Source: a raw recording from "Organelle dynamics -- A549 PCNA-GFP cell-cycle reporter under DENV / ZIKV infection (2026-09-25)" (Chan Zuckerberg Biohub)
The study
Live A549 human lung adenocarcinoma cells, endogenously tagged with PCNA-GFP, were left uninfected (well C2) or infected with Dengue (C3) or Zika virus (C4) at MOI 5, with 33 fields filmed per condition. PCNA-GFP is a cell-cycle reporter that marks DNA replication foci in S phase. The collection pairs label-free and fluorescence imaging to follow cells and their organelles during infection.

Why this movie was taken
It is one Zika field from well C4, not chosen for what it shows, and may be uneventful. Left: PCNA-GFP fluorescence (white), a projection that may not span the cells' whole depth, shown at gamma 0.55 with fixed contrast; the brightest parts can saturate. Right: label-free phase of the same field, one plane only; not recorded in frame 9. No channel reports which cells are infected. There are 91 frames, 30 min apart, from 3 h to 48 h after infection, at 0.227 µm per pixel; virus was added before filming began. Bleaching, drift and focus are not corrected. Fields of one well can overlap, so they are not independent replicates.

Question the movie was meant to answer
What happens to PCNA-GFP level and pattern, cell-cycle progression and cell shape between 3 and 48 h after Zika virus was added, if anything changes, and does it differ from uninfected or Dengue fields?

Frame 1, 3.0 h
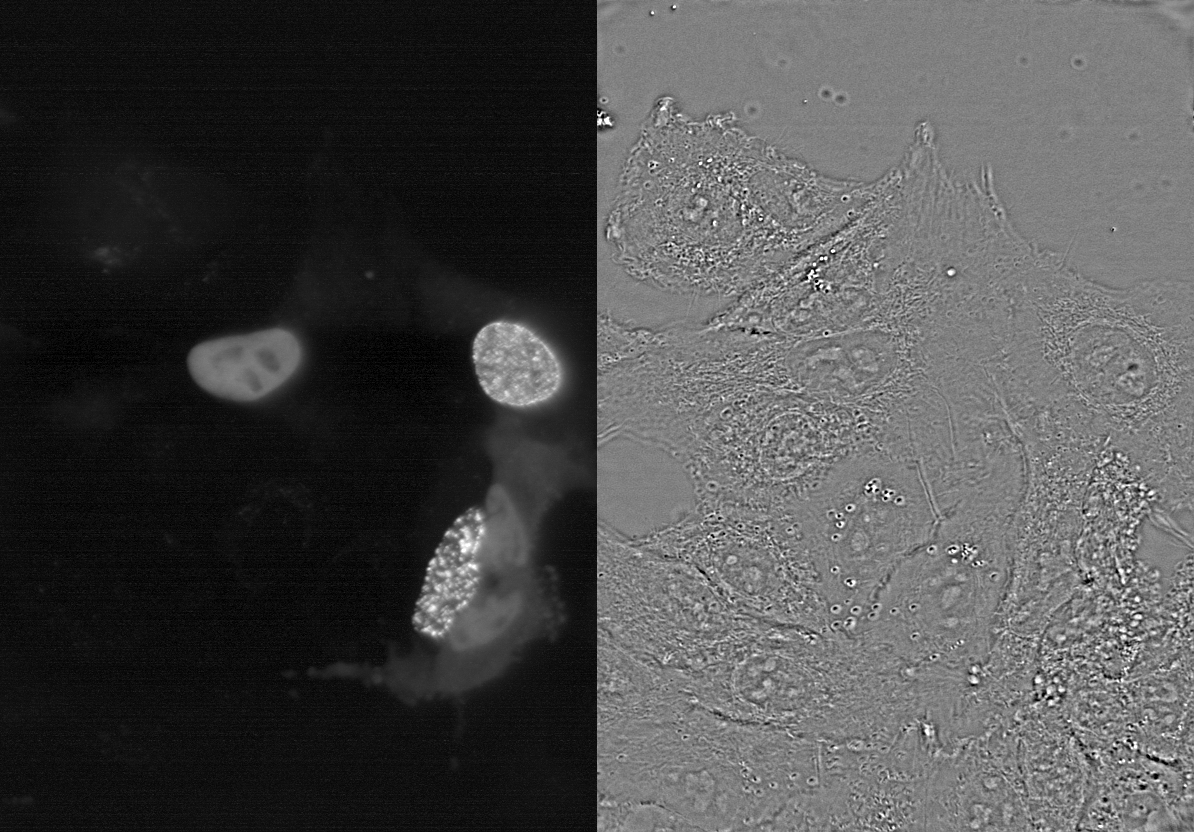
These A549 cells form a flat, spread epithelial sheet with a free edge, and most show an intact nucleus with prominent nucleoli, surrounded by granular cytoplasm. PCNA is the sliding clamp that holds DNA polymerases on the template. In S phase it gathers at replication sites, fine and scattered early, then at the nuclear and nucleolar rims, then in fewer, coarser foci over late-replicating heterochromatin. In G1 and G2 it is diffuse, so a smooth nucleus alone does not tell the two apart.

Three nuclei stand out. One is smooth with dark nucleoli, so it is not visibly replicating. One has dense, fine foci and a bright rim, suggesting early-to-mid S. The third has coarse foci, suggesting mid-to-late S. Beside it, PCNA-GFP also fills the cytoplasm of at least one cell, whose nucleus is only weakly outlined. Most cells in the phase image have little or no signal, so the reporter follows only a minority.

Zika replicates its RNA on ER membranes, without needing the host's replication forks. At 3 h it is probably still entering or beginning translation. The sheet looks healthy and unsynchronised, a baseline for asking whether infection later stalls S phase, blocks division or kills cells.

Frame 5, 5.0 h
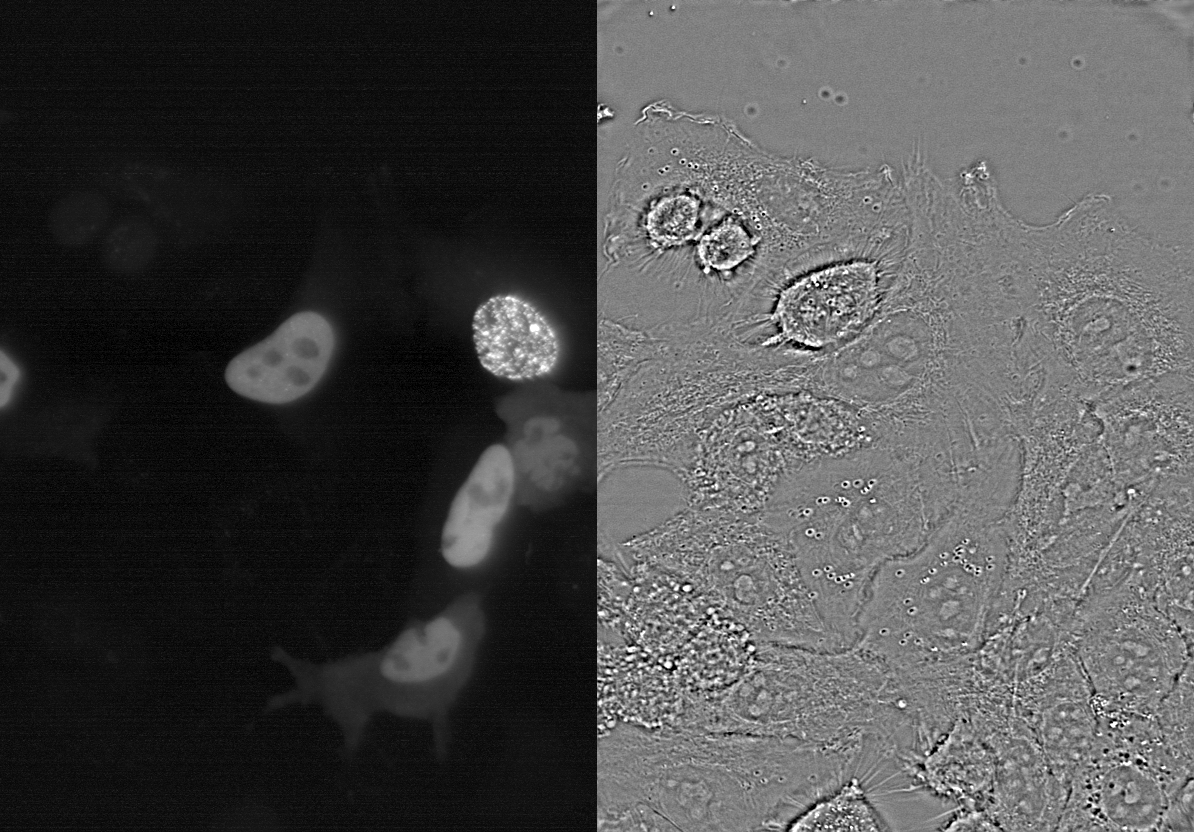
The cells are still cycling at 5 h, with S phase ending and mitoses completing. The elongated nucleus loses most of its coarse foci by 3.5 h, keeps a few at 4.0 h and is smooth by 4.5 h. Its last replication sites have probably finished and PCNA is unloaded, so this smooth nucleus can be placed in G2. The rounder S-phase nucleus shifts from fine to coarser, brighter foci as it moves toward later-replicating chromatin, while the originally smooth nucleus stays diffuse.

In phase, three cells round up and split into pairs, two of which are already flattening. The newest pair, near the free edge, is faintly PCNA-positive. Two other cells are rounding at 5.0 h, their retraction fibres still attached.

The cytoplasmic signal noted earlier belongs to two cells that now move apart, probably sisters from a recent division. The lower one's nucleus stands out more, consistent with PCNA re-import. Zika has evidently not stopped DNA synthesis or division across this field, though no marker shows which cells are infected.

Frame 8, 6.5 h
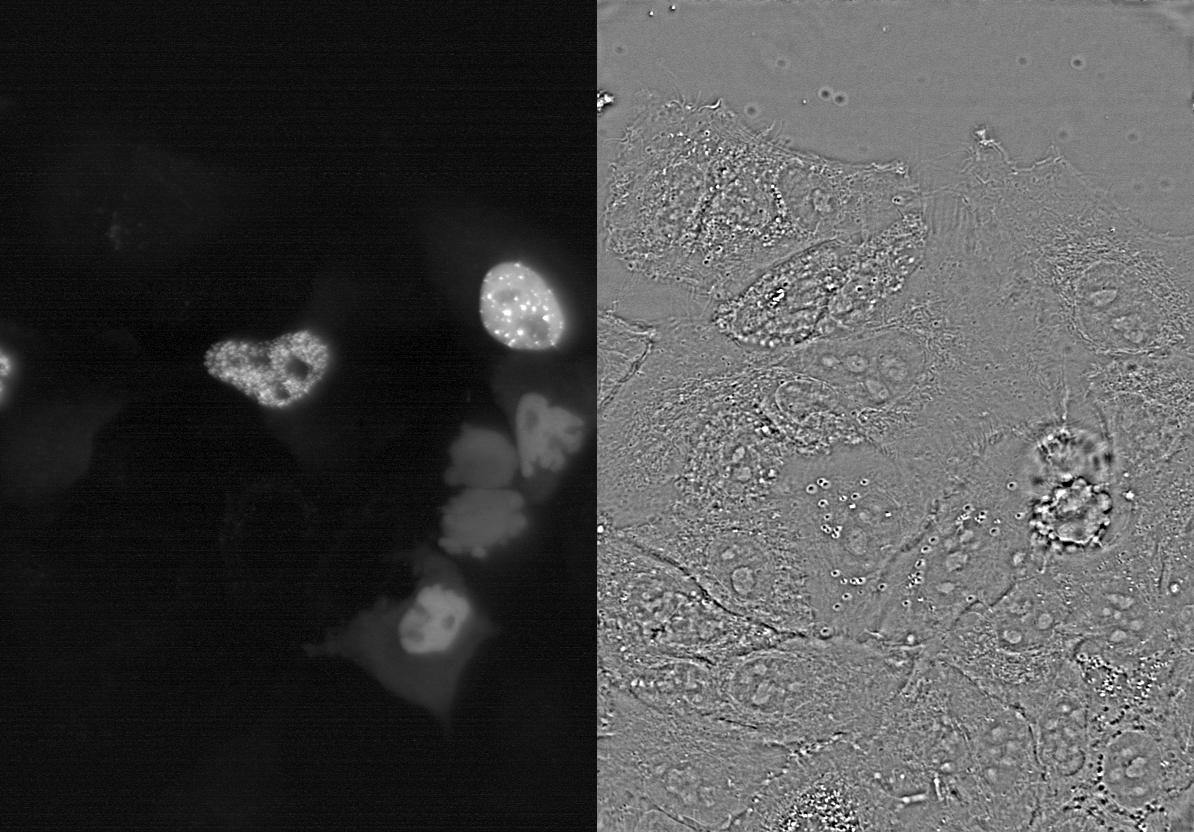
The cell cycle is running through its main transitions here, 5 to 6.5 h after virus addition. The elongated nucleus loses its nucleolar gaps at 5.5 h, as expected when nucleoli disassemble in prophase. By 6.0 h the cell is a sphere filled evenly with PCNA-GFP, so its nuclear envelope has broken down, and by 6.5 h it has split into two blebbing daughters. This confirms the G2 call: prophase follows the last foci by only about 1 to 1.5 h, and division by about 2 to 2.5 h. An unlabelled cell that was rounding beside the smooth nucleus at 5.0 h has also split and is respreading at 5.5 h.

The long-smooth nucleus acquires fine foci at 5.5 h and denser ones by 6.5 h, which places it in G1 before and shows new origin firing. The nucleus at the field edge appears to do the same. The rounder nucleus peaks in coarse foci at 6.0 h, then keeps only a few over a diffuse background, as PCNA unloads near the end of S.

The earlier sisters' lobed nuclei stand out more from their cytoplasm, consistent with continued PCNA import. The pair near the free edge flattens. Nothing here suggests a Zika-imposed block yet, although infection of these cells is unconfirmed.

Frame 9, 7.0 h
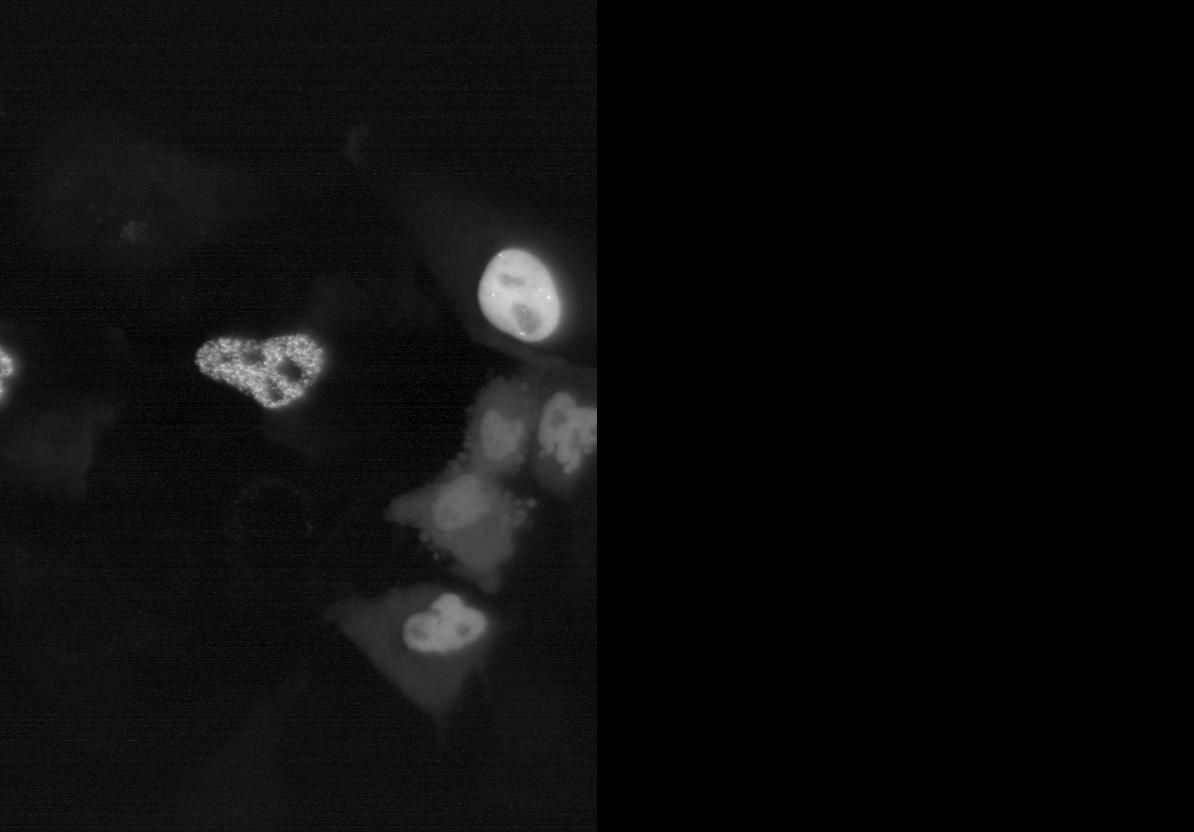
The two newest daughters are leaving mitosis and rebuilding their nuclei. At 6.5 h PCNA-GFP filled each cell evenly; now each has a faint nucleus brighter than its cytoplasm, so the envelope has probably resealed and import begun. The nuclei lack the clear nucleolar gaps of the older sisters, whose lobed nuclei also contrast more with their cytoplasm, suggesting that nucleoli and full import take longer to recover. The lower daughter is already spreading, while both still bleb at their edges, as is common when the cortex relaxes after division.

The rounder nucleus is finishing S phase: its many bright foci shrink to a few small spots within 30 min, while the nucleoplasm stays bright. PCNA is probably being unloaded into the soluble pool rather than destroyed. The irregular nucleus keeps its dense, fine foci, as expected in early S.

Both replication and mitotic exit therefore proceed at 7 h. Phase was not recorded, so the unlabelled cells cannot be assessed.

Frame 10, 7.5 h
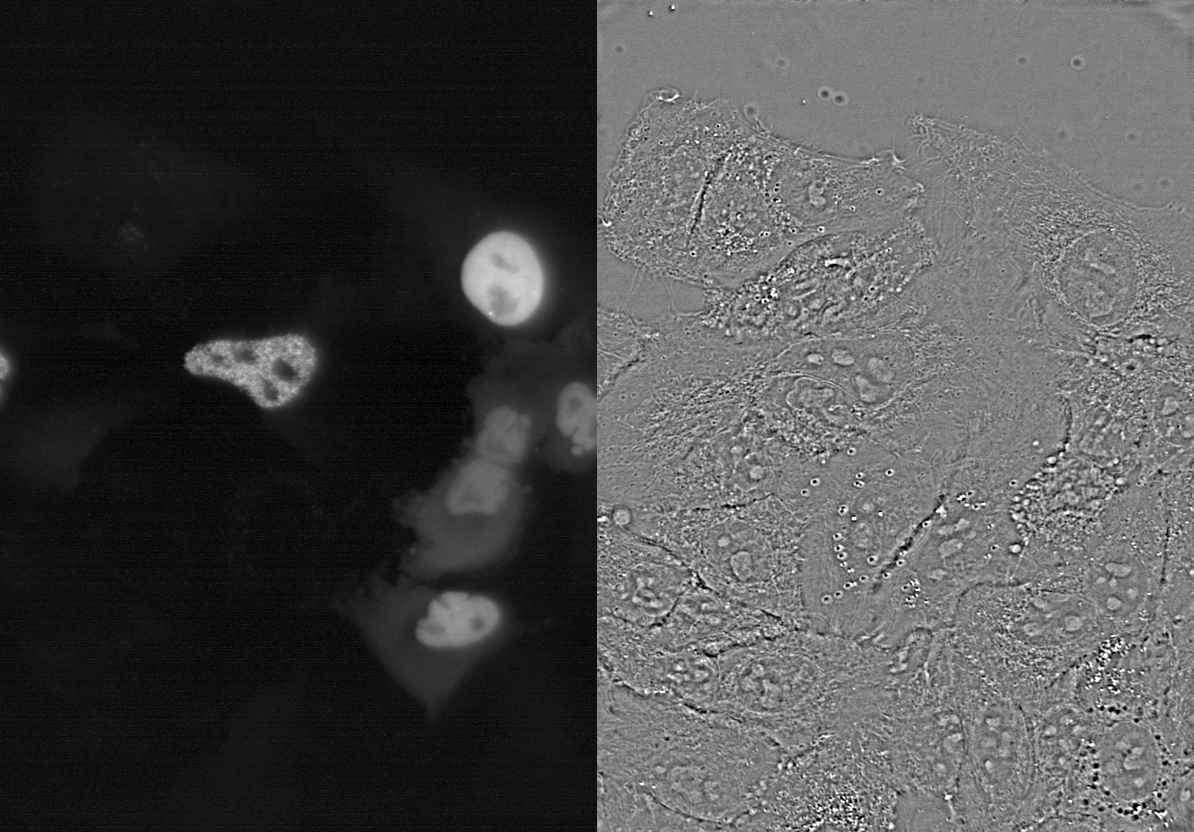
The rounder nucleus has all but finished S phase. Its scattered small foci of 7.0 h are down to about one, at the edge of a nucleolus, while diffuse PCNA-GFP stays bright. The last replicating segment is probably perinucleolar heterochromatin, a typically late-replicating region. The nucleoli are still intact, so the cell is at the S/G2 boundary and not yet in prophase. If it follows the elongated cell's timing, it should round up within an hour or two, which gives a test for a G2 delay.

The newest daughters are re-adhering as G1 cells. Most blebs are gone, the lower cell has spread further, and their nuclei have sharper outlines with faint darker patches, probably nucleoli re-forming. PCNA remains abundant in their cytoplasm, so nuclear accumulation is still incomplete. The older sister's nucleus is becoming less lobed as it matures.

The irregular nucleus keeps its dense early-S foci. Phase shows an intact sheet, with no clear sign of infection damage.

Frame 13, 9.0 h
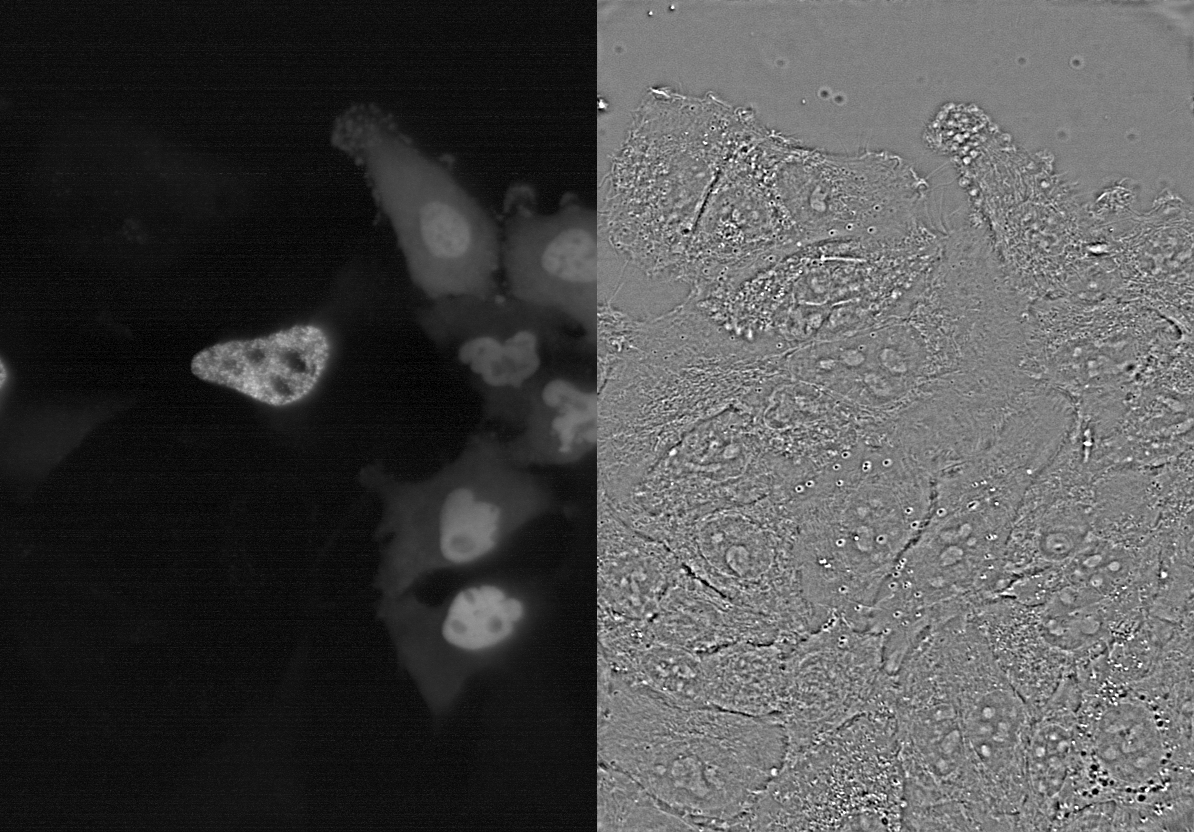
The rounder cell passes the G2 test: it enters mitosis without a visible delay. Its nucleolar gaps have nearly gone by 8.0 h, a sign of prophase. By 8.5 h PCNA-GFP, no longer confined by a nuclear envelope, fills a cell already pinching in two. Only about 1 h separates its last focus from cleavage, faster than the elongated cell. The dimmer signal mainly reflects spreading of the same pool through the cytoplasm, not necessarily PCNA loss.

By 9.0 h both daughters have re-formed nuclei that concentrate PCNA, with small dark patches that are probably nascent nucleoli. One respreads with a blebbing tip toward where a retraction fibre had stayed anchored, probably using it as an adhesion track.

The 6.5 h sisters move apart as G1 cells. The lower nucleus gains contrast and a clear nucleolar gap, while the upper stays lobed. The irregular nucleus enlarges slightly and keeps fine foci, consistent with continued early S. No cell-cycle block is apparent at 9 h, though infection remains unconfirmed.

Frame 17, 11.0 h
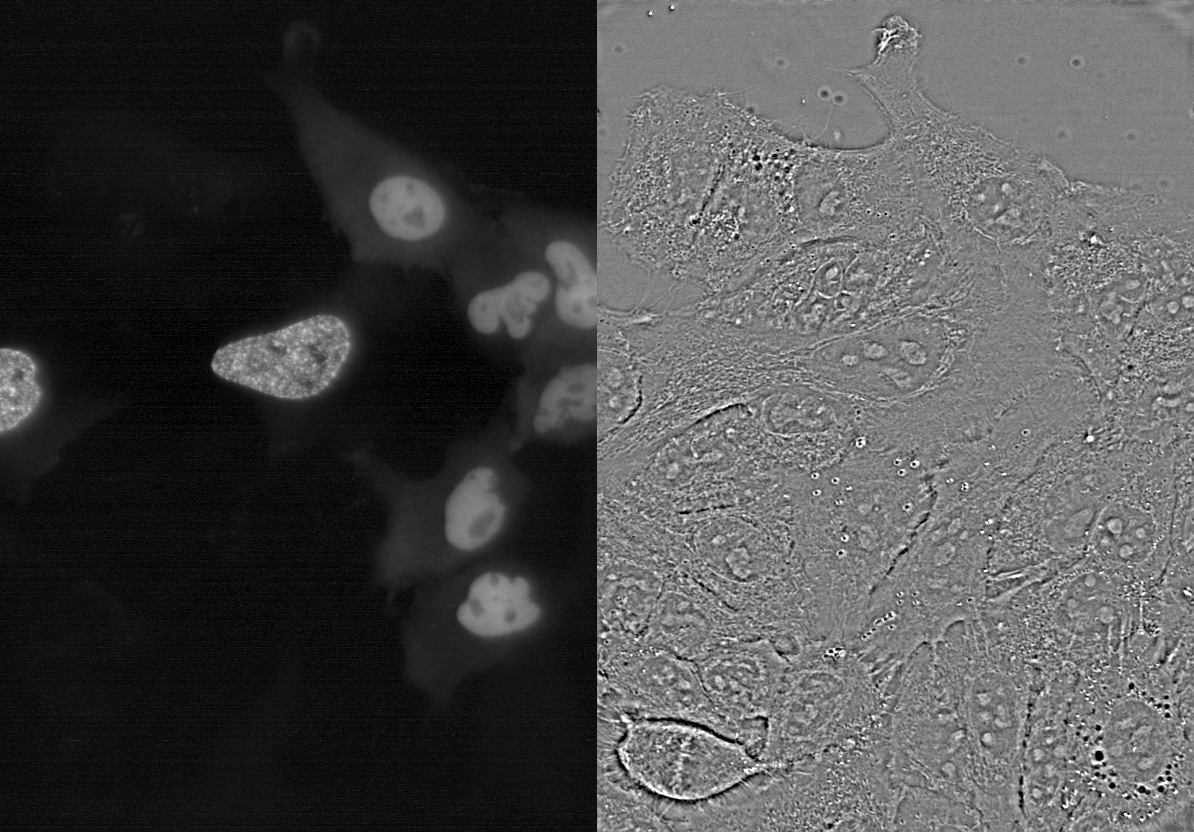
The newest daughters rebuild their G1 nuclei and spread. In the upper one, nuclear import is fastest early: its nucleus enlarges and gains PCNA-GFP contrast mostly between 9.0 and 9.5 h, then its nucleoli become clearer gaps. The blebs subside, and its leading end extends into the free space with a ruffled tip, suggesting that actin-driven protrusion has replaced bleb-based respreading. Its sister's nucleus becomes elongated and curved beside the older, lobed nuclei. None of these G1 nuclei shows replication foci, while one older nucleus smooths toward an oval.

The irregular nucleus, about 5.5 h after its first foci, still has dense, fine ones and narrower nucleolar gaps, so it probably remains in early-to-mid S. The focus-bearing nucleus entering from the field edge supports the earlier call of a second S-phase cell.

A cell with no evident PCNA-GFP abruptly rounds up by 11.0 h, with a band across its middle that is probably a metaphase plate. Mitotic entry thus continues, with no Zika effect evident yet.

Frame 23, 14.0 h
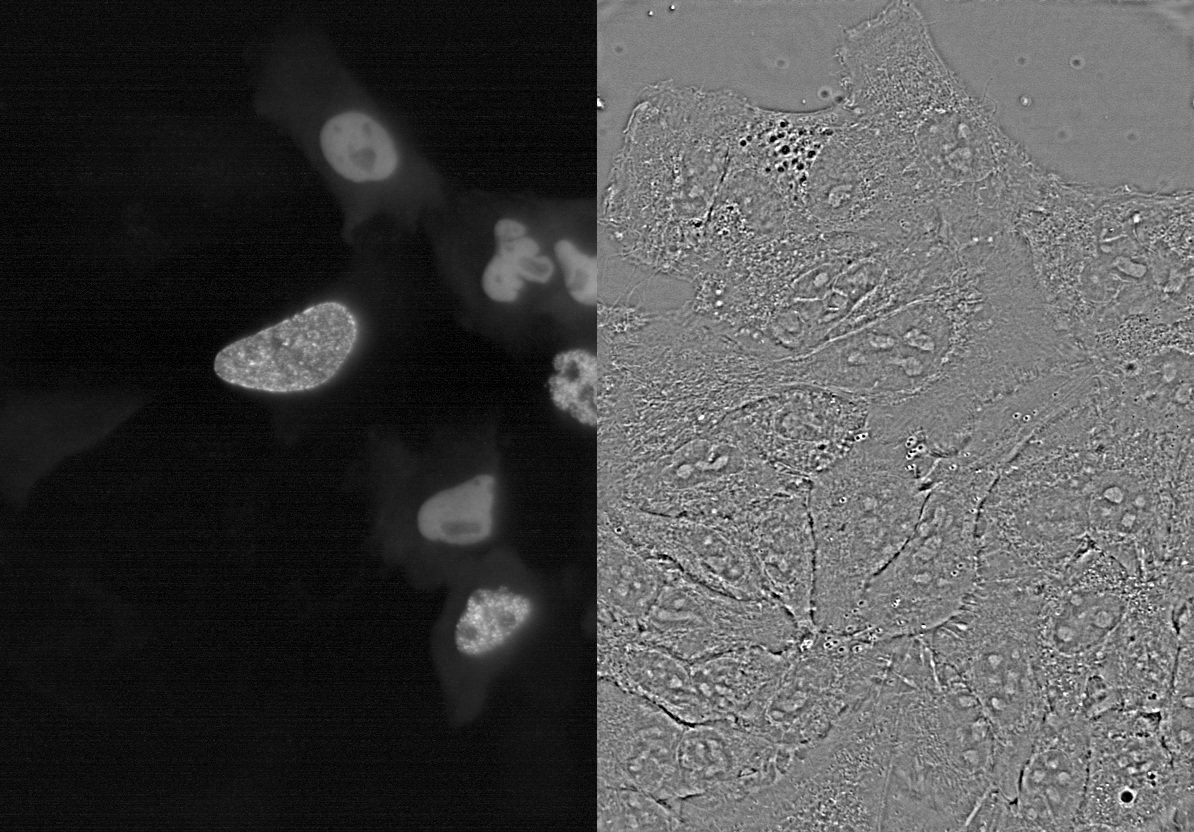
Two older G1 cells enter S phase in this interval. The lobed nucleus at the field edge is at most grainy at 12.0 h and carries dense foci by 12.5 h. The lowest labelled nucleus is smooth at 13.5 h and full of foci at 14.0 h, so PCNA loading becomes visible within one frame. The nuclei in between, including the most recent daughters, stay smooth and presumably in G1.

The irregular nucleus, about 8.5 h after its first foci, keeps fine foci and a bright rim. Its PCNA-dark gaps fill in although phase still shows nucleoli, so this is not prophase; perinucleolar DNA is probably replicating. Mid-S is likeliest, though a slow fork rate cannot be excluded.

The earlier metaphase cell is already flat at 11.5 h. Another rounds at 12.0 h, splits by 12.5 h and respreads. The leading daughter replaces its blebby tip with a broad lamella and migrates into free space.

Infection has imposed no visible G1/S or mitotic block here by 14 h.

